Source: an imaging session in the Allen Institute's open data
# One picture in eight raises the standing activity of inhibitory cells in a patch of visual cortex

A mouse watched eight photographs for an hour, each flashed many times before the next took over. The inhibitory neurons in one patch of its primary visual cortex treated one of them differently. Whenever the picture catalogued as image 62 was in play, most of these cells rose to a higher level of activity and stayed there, through the flashes and the grey gaps alike, for tens of seconds. In upper layer 2/3, the step in their calcium signal was several times the ripple made by the flashes themselves. The mouse ran and licked no differently.

When the task ended and the screen went blank, largely the same cells rose again. So image 62 may be the one picture that fails to hold them down. This slow, shared behaviour was strongest in the upper layers. Deeper inhibitory cells followed each flash more closely and disagreed about which picture set the highest level.

## The circuit and the experiment

Cortical inhibition comes from several families of cells. Parvalbumin (PV) cells inhibit the bodies of excitatory neurons, and somatostatin (SST) cells inhibit their dendrites. VIP cells mainly inhibit other inhibitory cells, especially SST cells, which inhibit them in return. Lamp5 and Sncg cells are common near the surface. More activity among inhibitory neurons therefore need not mean more inhibition of excitatory ones.

In this six-month-old female mouse, inhibitory cells of all families carried the calcium indicator jGCaMP8s. The families cannot be told apart here, so every assignment to a family below is an inference. The two-photon recording, from the Allen Institute, covers 691 cell bodies in a column 400 µm wide. They lie at eight depths from 40 to 331 µm, roughly from layer 1 to the top of layer 4, each sampled about 9.5 times a second. Activity is given as the percentage rise of fluorescence over a cell's baseline (ΔF/F), and differences are given in points of that scale.

The mouse, thirsty and head-fixed on a running wheel, was in training on a change-detection task. A picture appeared for a quarter of a second, followed by half a second of grey, in series lasting a median of 23 s. Licking when the picture changed earned water, and licking early postponed the change.

This animal both looked and guessed. It caught 114 of 130 changes (88%), with a median reaction time of 0.37 s. It also began a bout of licking about every 4.5 s, and 651 of its 767 bouts earned nothing. After an equally long wait, it licked at 41% of unchanged flashes. It ran steadily for only 6% of the hour.

## A level set by the picture

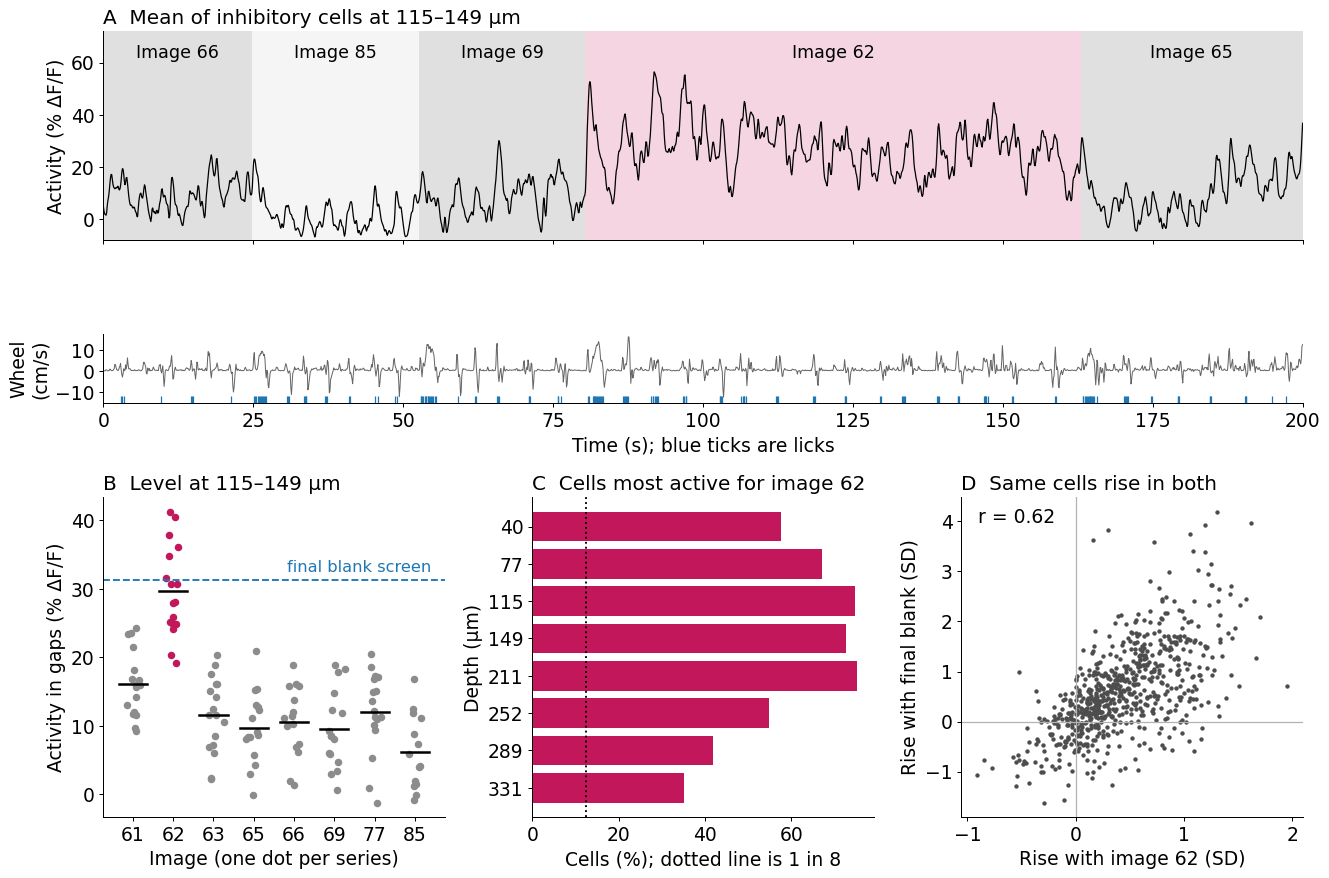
### 1. Most cells are most active under the same image

In the last 0.2 s of the grey gap, once a series was under way and the mouse was not running, 96% of cells had a level of activity that depended on which picture was being repeated. A single gap was enough to name the picture more than 99% of the time, in series not used to learn the patterns.

The cells did not share the pictures out evenly. Image 62 gave the highest level in 61% of them, and the runner-up in 11%. The share was 74% at 115–149 µm and 39% at 289–331 µm (panel C). Because these cells fluctuate together, some picture would win about 31% by luck, but a share as large as the observed one arose in fewer than 1% of shuffles.

At 115–149 µm, the gaps of image 62 averaged 30% ΔF/F, against 6–16% for the other seven pictures (panel B). Running aside, image 62 held the cells above every series of every other picture in 14 of its 17 series. The mean step was 19 points, whereas a typical cell there rippled by about 3 points with each flash. At 289–331 µm the step was only about 5 points, slightly less than the ripple.

Calcium signals are slow, which smooths the ripple and helps to bridge the gaps. In firing estimated by allowing for this, the step at 115–149 µm still lasted through the grey, but was only 1.2 to 1.5 times the ripple.

Movement does not account for the step. Outside running, the wheel averaged 0.8 cm/s under image 62 and the other pictures alike, and the step was the same size when the mouse was sitting still without licking. Running lifted most of the same cells, but in different proportions: its effect correlated only about 0.3 with that of image 62. At 115–149 µm the step was about six times larger in cell bodies than in the surrounding mesh of fibres, so it was not background glow.

The probable cause is shared input. Neurons in so narrow a column view nearly the same patch of the screen, and inhibitory cells are known to pool input from many neighbours. Whatever image 62 shows in that patch would reach most of them.

### 2. A blank screen lifts the same cells

After the last flash, the cells at 115–149 µm climbed to 31% ΔF/F, matching their level under image 62; the shallowest cells overshot theirs (19% against 10%). Across the whole column, the cells lifted most by image 62 were lifted most by the blank screen (correlation 0.62, panel D). None of 201 equally long stretches under the other pictures resembled image 62 so closely; the best reached 0.49.

Other work offers a mechanism. VIP cells respond to low contrast and are suppressed by high contrast, while SST cells have the complementary preference (Millman et al., 2020, eLife). Sncg cells are uniformly suppressed by visual stimuli, although the other families are mostly excited (Bugeon et al., 2022, Nature). My guess is that seven pictures recruit a suppressive pathway, perhaps through SST cells, and that image 62 offers this patch of cortex too little contrast to do so. The pictures were not available for checking this.

Three things argue for caution. The final blank is one 15 s observation, made just after the mouse's expectations were broken. The blank before the task gave only an intermediate level (21%) and a weaker match (0.35). And flashes of image 62 evoked brief responses of ordinary size, so the circuit certainly saw it. Extra excitation remains a possible explanation.

### 3. Upper cells agree on one picture, deep cells differ, and both keep their preferences

The standing levels of two cells across the eight pictures correlated at 0.33 when they were 15–50 µm apart in one plane, and at 0.30 when they were more than 200 µm apart. Their unexplained flash-to-flash fluctuations were similarly widespread (0.20 and 0.17).

Depth mattered much more. Pairs within the top 150 µm agreed in their preferences at about 0.45, while pairs at 289–331 µm agreed at less than 0.1. The deep cells were not simply noisy, since each matched its own preferences between the two halves of the session at a median of 0.80.

Most of the agreement was about image 62. Over the other seven pictures, upper pairs agreed at only 0.14 and deep pairs not at all, and close neighbours were somewhat more alike than distant cells (0.14 against 0.06). The contrast between depths also belonged to the standing level alone. In their brief responses to each flash, deep pairs agreed about as well as upper ones (0.24 and 0.20).

Preferences were stable. Over all cells the match between halves of the session was 0.79, close to the 0.82 found between alternating series, which leaves little room for drift within the hour. Without image 62 it was still 0.66. The single best picture was less secure: 64% of cells kept it, including 76% of those that began with image 62 and 42% of the rest.

A plausible reading is that cells at every depth have specific inputs of their own. Upper cells would receive, in addition, one signal spread over hundreds of micrometres, which image 62 happens to engage.

## Different clocks at different depths

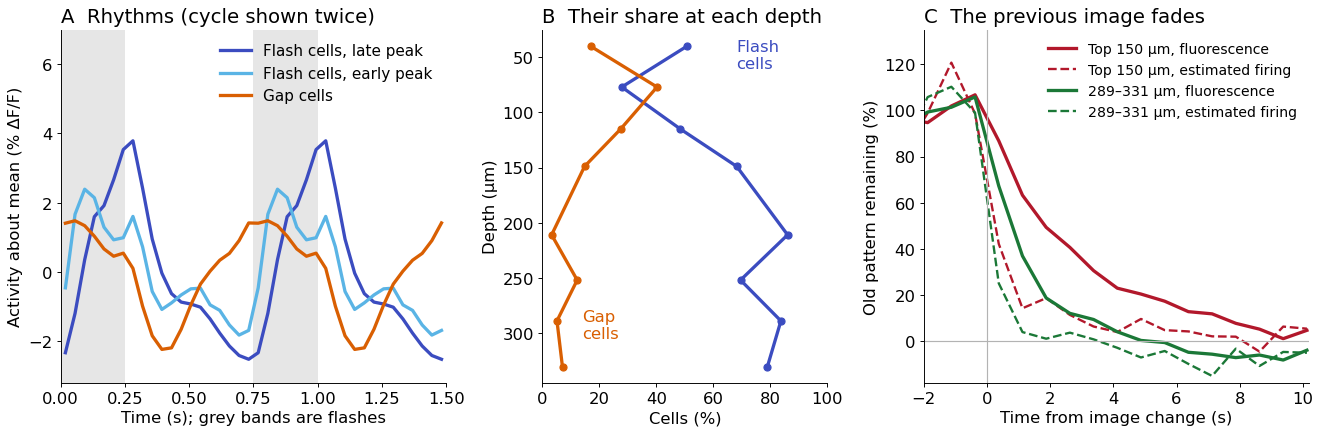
### 4. Some cells rise with the flash and others in the gap

On top of its standing level, nearly every cell (94%) followed the rhythm of the flashes. Flash cells, 64% of the total, rose mainly with the picture. Most peaked about 0.25 s after its onset, but a quarter of them jumped at once and peaked at about 0.1 s. Gap cells, 16%, climbed mainly during the grey, peaked around the arrival of the next picture and then fell. The rest had weak or mixed rhythms, and these names divide a continuous range of timings.

Gap cells made up 30% of the population at 40–77 µm and 6% at 289–331 µm. The shallowest cells were dim, but the gradient was steeper still among cells of similar brightness (65% against 5%).

Gap cells behave as VIP cells do with familiar pictures in this task, ramping between flashes and dropping after picture onset (Garrett et al., 2020, eLife). Here that pattern is present during training. It could reflect anticipation or just recovery from suppression; no flash was ever omitted, so the two cannot be separated. Flash cells probably include most PV and SST cells.

The preference for image 62 cut across this division, appearing in 56% of gap cells and 59% of flash cells. That counts against attributing the standing level to VIP cells alone.

### 5. The previous picture lingers in upper cells, probably mostly as calcium

After a change, the old picture's pattern of fluorescence faded gradually. It fell to half in 0.8 s at 289–331 µm, in about 1.3 s at 211–252 µm, and in 1.9 s within the top 150 µm. Five seconds after the change, about 16% of it remained in the upper cells and essentially none in the deep ones. By 9–12 s it had gone everywhere.

This slowness was not special to pictures. Signals in upper cells generally decayed over about 1.5 s, twice as long as in deep cells, and they also fell more slowly when the mouse stopped running. Slower calcium clearance is the simplest explanation. In estimated firing, only about 14% of the old pattern remained in upper cells by the second flash of the new picture, and 4% in deep cells (panel C).

The circuit therefore probably switches within a flash or two at every depth. The small remainder in upper cells could be lingering inhibition or synaptic adaptation. Only electrical recordings could settle it, and nothing here shows that the mouse used the trace as a memory.

## The change and the choice

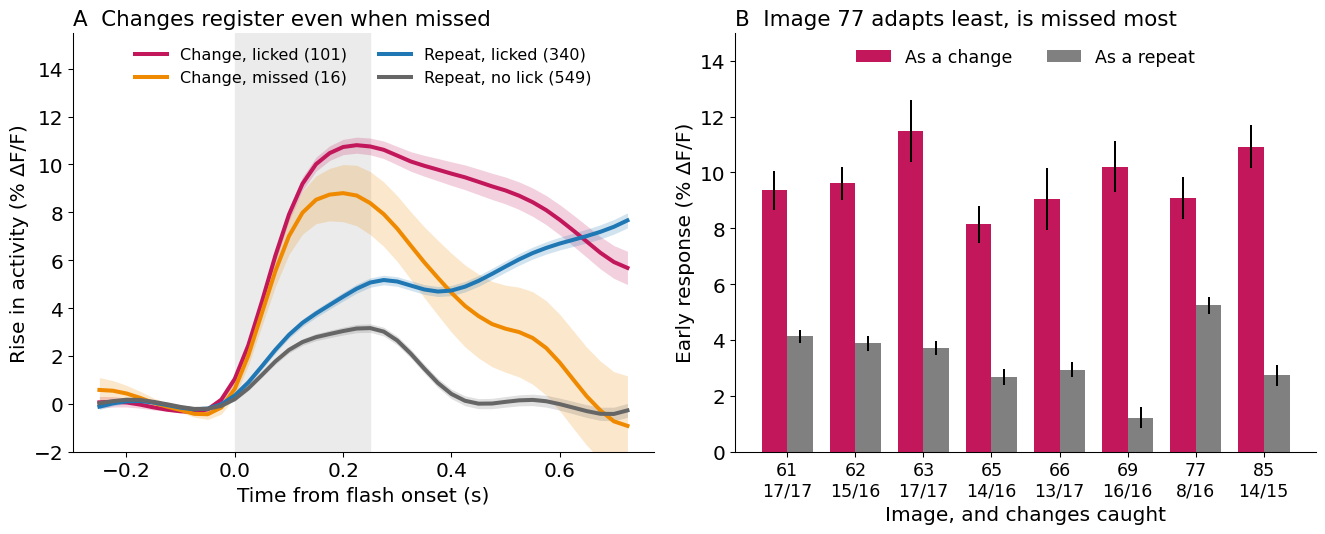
### 6. A change triples the response, even when the mouse misses it

In the first quarter second, before the tongue arrived, the population rose by 9.9 points on changes that the mouse caught. It rose by 2.8 points on repeats that the mouse rightly ignored. Preparing to lick explains little of the difference, because repeats that drew a mistaken lick gave only 3.9 points. Two thirds of cells responded significantly more to caught changes than to those false alarms, and none significantly less. Even gap cells, which barely rose for a repeat (1 point), rose for a change (6 points).

The 16 missed changes gave 8.7 points, not reliably less than caught ones. The response to the first flash identified the new picture on 13 of those 16 occasions. The change had reached this circuit even when the animal did nothing about it.

The likely mechanism is adaptation: repetition weakens the inputs serving one picture, and a new picture arrives through fresh ones. It acts quickly, since after missed changes the second flash already evoked a response of ordinary repeat size.

Image 77 is a suggestive exception. The mouse missed 8 of 16 changes to it, against 8 of 114 changes to all other pictures. It was also the picture to which the cells adapted least. As a change it evoked a nearly normal response (9.1 points against 9.8 for the others), but as a repeat it evoked the largest (5.3 against 3.1). If the mouse detects changes by how far a response stands out from that picture's usual one, image 77 should be the hardest. This is a guess from one picture: images 61 and 62 adapted only a little more and were almost always caught. Nor does it explain single trials, since caught and missed changes to image 77 evoked the same response.

## What the animal's own actions add

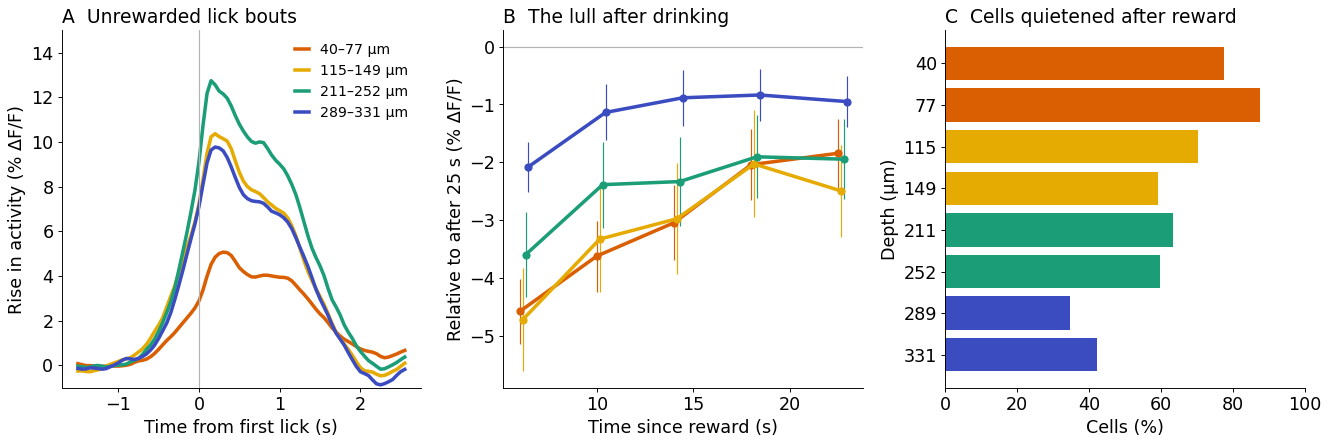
### 7. Guesses send a wave through the inhibitory population

Running raised activity in 87% of cells and lowered it in 3%, in line with earlier findings that locomotion recruits VIP, SST and PV cells during vision (Pakan et al., 2016, eLife). At 115–149 µm steady running added about 33 points, more than image 62 did. Over the hour, wheel movement and picture identity were about equally influential, uniquely explaining 15% and 16% of the average cell's flash-to-flash variance.

In this mostly stationary mouse, the commoner event was a guess, made up of a jerk of the wheel and a few licks, usually just after a flash. Around these unrewarded bouts, 90% of cells became more active. Over and above its usual flash response, the population began rising about 0.4 s before the first lick, peaked 0.2 s after it at 9 points, and had largely subsided by 1.7 s. A guess thus moved the cells about as much as a real change did, and guesses were nearly five times as frequent. The wave was largest at 211–252 µm.

Licking also shook the brain. The wave survived this, keeping about 90% of its size in the quarter of bouts with the least tissue movement. Apparent inhibition by licking mostly did not: it shrank from 10% of cells to 4% once movement was allowed for, and should not be trusted.

The early onset suggests a signal tied to starting an action, carried by feedback from other cortical areas or by a neuromodulator such as acetylcholine. It is probably not specific to the tongue, since licks added only about 1% of explained variance beyond the wheel and the other factors.

### 8. A rewarded change is followed by a long lull, clearest near the surface

Reward is known to activate most VIP cells across the cortex during early learning of an auditory task (Szadai et al., 2022, eLife). This mixed population showed no added burst on average. About a second after a rewarded lick it was already back at its starting level, even though the mouse was drinking and pushing the wheel at about 9 cm/s. After a fruitless lick it was still about 7 points up.

A lull followed. Between 4 and 12 s after water, 83% of cells at 40–77 µm were reliably less active than they were after 25 s or more without it, allowing for picture, running and licking. At 289–331 µm the share was 38%. The shallow cells sat 4.2 points lower (95% interval 3.2 to 5.2), or about 3 points with all stretches near running left out, and had recovered only about half of the drop by 20 s. The lull reached 74% of gap cells and 44% of flash cells. It was widespread but modest, explaining about 1% of variance.

Every reward came with a new picture, so either could be the cause. Missed changes, which brought no water, were followed by a smaller dip in the shallow cells (1 to 2 points), but with only 16 misses the difference was not reliable.

A dip in arousal after drinking is my best guess. The cells most excited by running were the most quietened (correlation 0.53), and the mouse ran during 1% of the lull against 9% of long waits. It kept guessing at the same rate, however, so these cells were not tracking its readiness to lick. Pupil size was not available to test arousal directly.

## What this adds up to

In this one column of one mouse, inhibitory cells carried two kinds of signal. A fast one, strongest at depth, marked each flash and tripled when the picture changed. A slow one, strongest in the upper layers, reflected which picture was repeating and how recently the mouse had caught a change and drunk. Running and guessing lifted nearly all the cells.

The dominance of image 62 probably belongs to this patch of the visual field, and another column might favour another picture. The lesson more likely to generalise is that the grey gap is no neutral baseline. Each flash arrives in an inhibitory network whose state has been set by the preceding flashes, and in the upper layers that state can differ between pictures by at least as much as the response to a repeated flash.

